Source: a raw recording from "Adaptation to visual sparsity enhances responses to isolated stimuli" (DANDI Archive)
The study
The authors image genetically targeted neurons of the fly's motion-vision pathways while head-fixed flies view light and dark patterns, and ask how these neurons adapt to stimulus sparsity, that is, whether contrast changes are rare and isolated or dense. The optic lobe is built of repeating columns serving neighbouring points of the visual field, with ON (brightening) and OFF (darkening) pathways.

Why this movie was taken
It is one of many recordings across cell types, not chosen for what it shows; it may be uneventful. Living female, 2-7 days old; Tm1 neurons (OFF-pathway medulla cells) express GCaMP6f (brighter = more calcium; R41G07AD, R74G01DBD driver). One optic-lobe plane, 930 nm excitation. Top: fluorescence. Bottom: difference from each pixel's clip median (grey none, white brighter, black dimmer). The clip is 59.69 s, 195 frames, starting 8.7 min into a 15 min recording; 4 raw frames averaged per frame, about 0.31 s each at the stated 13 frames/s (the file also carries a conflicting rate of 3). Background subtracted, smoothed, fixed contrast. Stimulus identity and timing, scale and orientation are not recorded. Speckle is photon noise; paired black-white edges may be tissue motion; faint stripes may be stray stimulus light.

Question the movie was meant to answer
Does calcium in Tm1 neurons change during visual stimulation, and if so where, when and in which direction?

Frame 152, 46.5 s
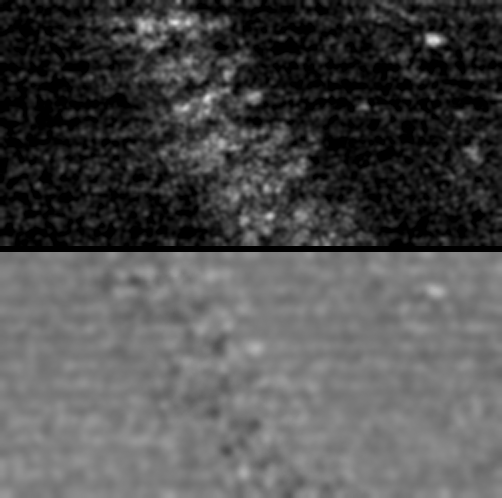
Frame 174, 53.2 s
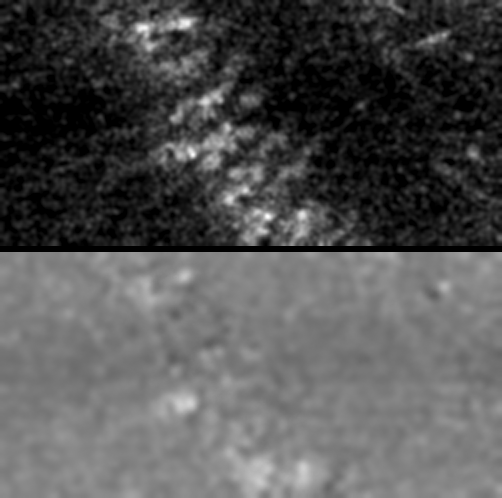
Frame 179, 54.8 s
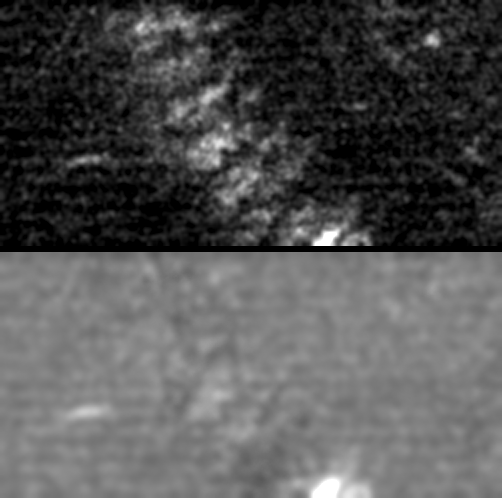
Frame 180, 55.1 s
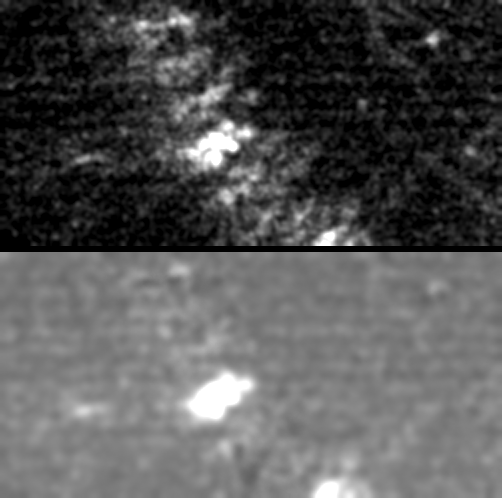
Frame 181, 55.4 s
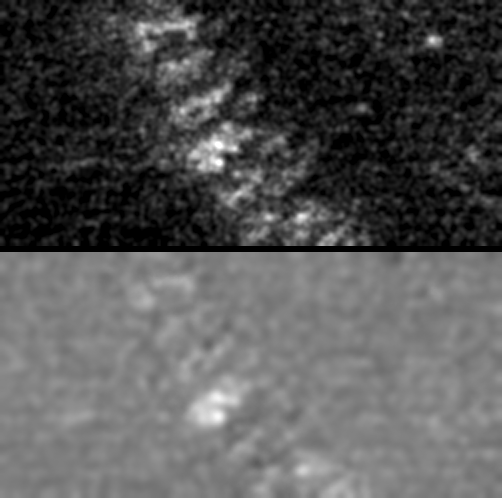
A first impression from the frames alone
A fibre flashes with the middle arbor in some events and without it in others. Seen: the fibre brightens three- to fivefold at 44.9, 54.8-55.1, 56.0 and 59.1 s while parallel fibres do not. It shares the middle arbor's events at 54.8-56.0 s, but is brightest and longest at 59.1 s when that arbor barely rises. Not in the notes: at 40.9 s a streak runs outward from the outer part of the middle arbor, apparently along nearly the same course, so the two may be continuous. Inference: if so, axon and terminal calcium can dissociate in one Tm1 cell, as when invasion of the terminal fails or presynaptic inhibition gates it. More ordinary readings are two cells with overlapping courses, or a terminal outside the plane.

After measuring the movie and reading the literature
Flashing fibre and nearby arbor: one cell unproven
A thin nerve fibre in a fly's visual system flashed four times, twice with the arbor beside it and twice without, but the streak thought to join them belongs to another fibre, so nothing shows that they are one cell.

The test this claim needs, tracing the fibre in depth to its own arbor, cannot be run on a single plane. Nor can a calcium-insensitive channel or stimulus times be checked. What follows concerns one fibre, one fly and four flashes.

The flashes are real. The fibre, visible in the average image, brightens at 44.9, 54.8-55.1, 56.0 and 59.1-59.4 s to 3.5-7 times its median. Neighbouring fibres do not follow. The middle arbor responds in 2 of the 4 flashes; at 59.1 s the fibre's largest flash meets an arbor rise about 12 noise s.d. below that predicted from 55.1 s.

The step to one cell fails at the streak seen at 40.9 s. It lies on a second fibre, B, which enters the outer middle arbor and co-varies with it (r 0.52; 0.46 after common brightness is removed). The flashing fibre does not (0.02; -0.07). The flash signal fades by x about 118 and is absent from the connecting segment: +2 +/- 8 against +168.

Several measurements go against two cells. The segment is also dark when the middle arbor fires, so that arbor is fed by a route we do not see, possibly fibre A out of plane. Outside the last flash, fibre and arbor correlate at 0.64. A weak spot near x 163, y 139 rises in A's frames, between the 95% and 99% null levels. On the other side, the distant bottom arbor coincides with the fibre about as improbably as the middle one, so shared timing does not identify a cell.

Could the data handling produce this? Averaging four raw frames cannot give a structure-specific mismatch of this size, since both are scanned in the same frames, but it limits the timing to 0.3 s. One plane can: a fibre and the arbor beside it in the image need not be joined. The one-minute excerpt gives only four flashes. Depth motion is unlikely but open; the largest flash is in a high-shift frame.

In two other Tm1 movies, fibres ending at the band matched an arbor in 26 of 32 events, those ending farther off in 5 of 12. The flashing fibre is of the second kind. One contacting fibre missed in 5 of 7 events, so contact is no guarantee.

Neighbouring Tm1 cells responding separately is expected from their confined receptive fields (PMC8371135). I give two cells about 77% and gated calcium in one cell about 10%. The source's abstract and record do not mention it; the paper itself could not be read.

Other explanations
Same cell, calcium gated between fibre and arbor: about 10%. For: 2 of 4 flashes shared, r 0.64 over frames 6-190, large ratio changes. Against: the continuity offered belongs to fibre B; a contacting control fibre matched its arbor in 26 of 32 events. One contacting fibre (5 of 7 events unmatched) goes against using that control as proof.
Same cell, with the responding part of its arbor out of plane: about 7%. Weak in-plane candidate near x 151-163, y 135-139: z 4.0 at f193, but 1.2-1.6 at f179-183 and 0.4 at f147; its six-frame mean of 47 lies between the 95% and 99% null levels (42.7, 58.2).
Depth motion: about 5%. For: f193 is a high-shift frame, and A's excess drops from 173 to 14 between f194 and f195, faster than the arbor decays. Against: one fibre only, other structures unchanged.
Noise: about 1%; six frames at z 6.8-17 on an existing ridge.

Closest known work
PMC8371135 (opened, selected passages) is nearest: GCaMP6f in Tm1, Tm2, Tm4 and Tm9 axon terminals; Tm1 responds to OFF bars within a confined region, so neighbouring Tm1 cells can respond separately. Passages read do not compare Tm1 fibre with terminal. Left as new would be one-cell fibre-arbor dissociation, which is not shown here.
PMC6797552 (opened, selected passages): EM of the second optic chiasm; Tm1, Tm2 and Tm9 of one column are not tightly bundled there. Anatomy only.
PMC13211874 (opened for Tm1): C2 and C3 contact Tm1; no subcellular comparison in the passages read.
PMC7541083 (opening of abstract only): local inhibition by APL in the mushroom body; a different cell.

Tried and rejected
First version of this report: it classed the finding as an artefact and used the dark connecting segment as strong evidence. Both are withdrawn: the flashes are real signal, and the segment is dark in the arbor's own events too. The suggestion that the middle arbor belongs to B is also withdrawn; B goes with the outer part.
Site active at all six frames: best minimum z 2.5 (x 362, y 233), below a typical frame maximum of 3.4. Highest band correlation with A: about 0.59 at the bottom right edge, above every circular shift; without events the best is 0.37 against a 0.29 null, so some weak shared drive with the band remains.
Control limits: best arbor chosen afterwards among many sites (shift-null 95% level 0.21-0.46), and fluorescence from a near arbor can leak into a short fibre mask.
Not possible here: full 15 min, unaveraged frames, volume, red marker, stimulus times. Band neuropil and the identity of A as a Tm1 fibre were not established.

